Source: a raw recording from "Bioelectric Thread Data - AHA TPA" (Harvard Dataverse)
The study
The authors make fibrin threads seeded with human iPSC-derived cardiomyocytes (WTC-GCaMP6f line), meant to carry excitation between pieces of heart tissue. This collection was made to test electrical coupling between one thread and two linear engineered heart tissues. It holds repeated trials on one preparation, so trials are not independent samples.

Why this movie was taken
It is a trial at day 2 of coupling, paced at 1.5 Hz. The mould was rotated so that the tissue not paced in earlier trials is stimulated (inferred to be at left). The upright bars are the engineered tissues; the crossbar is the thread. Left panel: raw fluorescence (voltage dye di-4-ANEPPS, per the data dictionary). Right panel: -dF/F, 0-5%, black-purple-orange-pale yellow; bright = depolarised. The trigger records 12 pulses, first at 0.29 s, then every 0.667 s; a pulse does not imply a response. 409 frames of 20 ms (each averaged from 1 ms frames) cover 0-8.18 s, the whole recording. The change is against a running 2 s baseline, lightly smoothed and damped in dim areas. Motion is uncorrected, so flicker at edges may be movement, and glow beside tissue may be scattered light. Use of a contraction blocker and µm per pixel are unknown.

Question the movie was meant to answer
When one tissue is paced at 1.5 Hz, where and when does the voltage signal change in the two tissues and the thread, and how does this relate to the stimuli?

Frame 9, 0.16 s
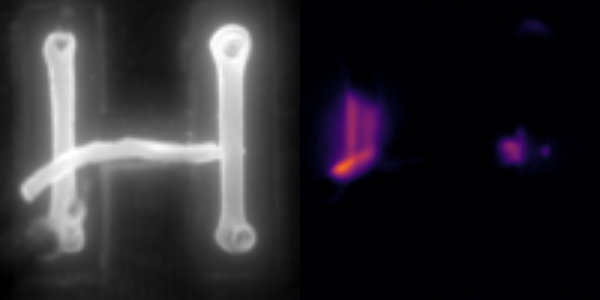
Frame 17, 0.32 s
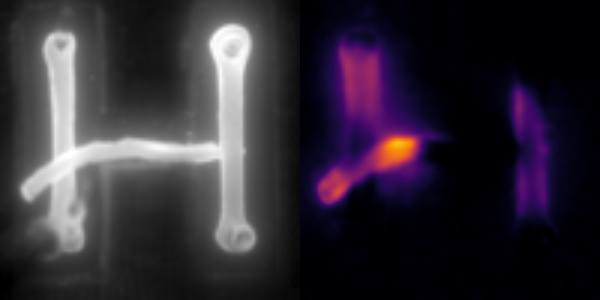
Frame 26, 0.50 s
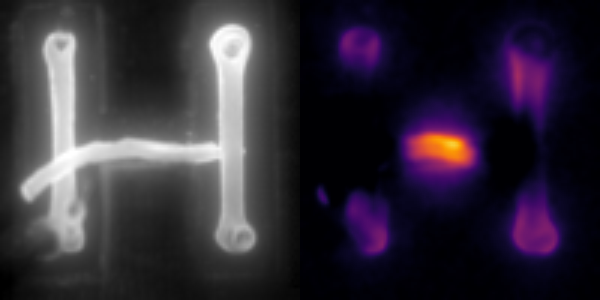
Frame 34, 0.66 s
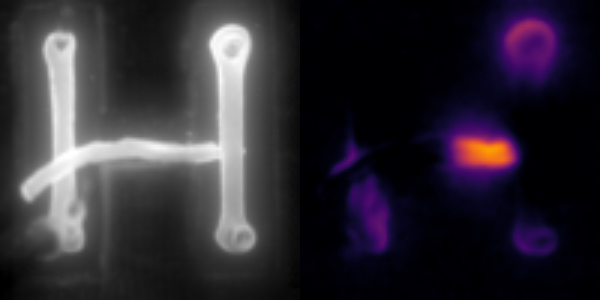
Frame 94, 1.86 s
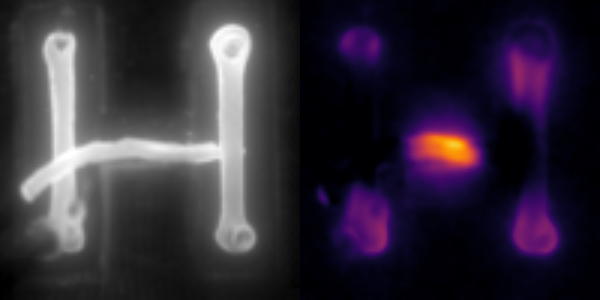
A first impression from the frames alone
The thread seems to ignite at one small site, on the free-end side of the overlap. When the thread begins to fire (0.16, 3.49, 4.19 s), the strongest signal is at the outer margin of the overlap and weakens toward the bridge. If this is the entry point, tissue and thread are coupled at a focal contact rather than along the whole overlap, and the bridge-bound wave must first cross the overlap. A small contact would explain both the long delay and the block. The earlier notes treat the crossing as a single point. The place is seen; the focal gap-junction contact is inferred.

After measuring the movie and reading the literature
Heart thread ignites at one repeatable spot
In one preparation, where a lab-grown heart-muscle thread lies across a strip of heart tissue, the thread first fired at the same small spot in the crossing on all 37 conducted beats measured, and the delay that grew from beat to beat before a skipped beat built up before that spot fired; why the spot is there is untested.

The missing test comes first: what makes the thread fire where it does is not settled. There is no staining, and no clean beat in which the tissue wave arrives from the other side. One rival, that the thread fires where the tissue wave first emerges, fits nearly as well as a focal contact.

What is seen is firm for this single preparation. The overlap mixes tissue and thread light, but on one beat the tissue fires and the thread does not. Subtracting it leaves the thread's own signal. On the thread axis the earliest point is x 17-19 in 37 of 37 conducted beats across five movies, 29 with subtraction at 1.5 Hz and 8 without at 0.5 Hz. Excitation then runs towards both the free end and the bridge. The site is over the left half of the tissue, not at the outer margin. That margin looks strongest because thread signal is larger there and because of an edge streak, which is also present in the blocked beat. The cited last frame, 245, is in that beat.

Could processing create it? Position holds without subtraction, with either blocked beat of 056, and with +/-40 ms misalignment at 20-50% thresholds; blocked minus blocked leaves at most 0.10%. Blurring a simultaneous overlap puts the earliest point at x 21, not 17-19. The unsmoothed raw average gives x 15-19. At a 70% threshold it scatters over x 15-19, and along the lower thread edge x 15-23 fire within 5 ms, so this is a small region, not a point.

In main, tissue-to-bridge latency grows 120 to 175 ms, one beat is lost, and latency drops to 61 ms. Tissue-to-site time carries the growth (20 to 60 ms), while site-to-bridge stays 105-115 ms in 9 of 10 beats. The growth and the block thus lie before ignition; crossing the overlap adds a constant share.

For a restricted contact: the site is off-centre, and a blurred focus at x 18 reproduces the timing well. Against: tissue emerges first at x 17-18, its copied order also gives x 17, and a uniform-contact cable also ignites at one point, though at x 20-21.

The record reports only successful propagation; no source paper was found. The nearest opened paper, PMC10154624, shows a growing boundary step delay and Wenckebach block in rabbit AV node. What remains new is the same behaviour at a thread contact with a site that stays put.

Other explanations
1. Site set by where the tissue wave arrives first. About 0.4, overlapping with 2. For: tissue above the thread is earliest at x 17-18, with x 23-24 about 30-40 ms later; copied order puts the site at x=17. Against: at 1.5 Hz the thread fires about 140-180 ms after local tissue (inferred), when all columns have fired; in the toy cable a 40 ms left-first source moved the uniform-contact site by under 1 px; copied timing is too quick towards the bridge (x29 45-60 ms against 85 seen), though slower thread conduction could mend that.

2. Broad weak contact with ignition at the source-sink optimum. About 0.3. For: single ignition point in a cable; near-simultaneous lower edge. Against: predicted at x 20-21.2, or x=21 after blur, not 17-19.

3. Artefact of tissue light, movement, smoothing or averaging. About 0.05 for the site; correct for the edge streak. The site is unchanged without subtraction, with either blocked beat of 056, and with +/-40 ms misalignment at 20-50% thresholds (x 17-19 throughout). Blocked minus blocked in 056 leaves at most 0.10%.

4. A locally more excitable patch of thread. Not tested; about 0.15 as a contributor.

5. Field or mechanical triggering. Not tested; low.

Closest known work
Nearest opened: PMC10154624 (passages), rabbit AV node and Purkinje junctions, same dye. Same: the step delay at the atrium-AVN boundary grows 26 to 89 ms while downstream conduction stays stable, then block there; discrete Purkinje-ventricular junctions. Different: native tissue, and the AVN initial site moves with rapid pacing. Left as new here: the same behaviour at a thread-to-engineered-tissue contact, with a site that does not move between beats or between 0.5 and 1.5 Hz.

PMC12477673 (opened, passages): mini engineered tissues in rabbit myocardium. Same: intermittent coupling, delays 89 +/- 50 ms. Different: 2:1 to 4:1 ratios, field-effect model, no entry-site map in the passages read.

Not opened, abstract openings only: PMC3917859 (model, discrete Purkinje-myocyte sites); PMC6004416 (stem-cell cardiomyocytes on fibrin microthreads, contraction); PMC9007348 (patch-host coupling in silico).

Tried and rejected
- Brightness ranking of first frames: rejected, amplitude varies 2.5-3.8% along the axis and is lowest at the site.
- Post-pause site shift (centroid x 21.7): not accepted; the thresholded area probably includes the movement streak, and the axis 50% time stays at x 17-19. The centroid is a measurement against me and is kept on record.
- Main and 058 as copies: rejected, raw frames differ. A check then failed on an indexing error; redone in a check.
- 033 as a reversal test: one beat, movement and clipping; not counted.
- Toy cable and synthetic blur: assumed kinetics and blur, plausibility only. Neither excludes tissue-arrival order.

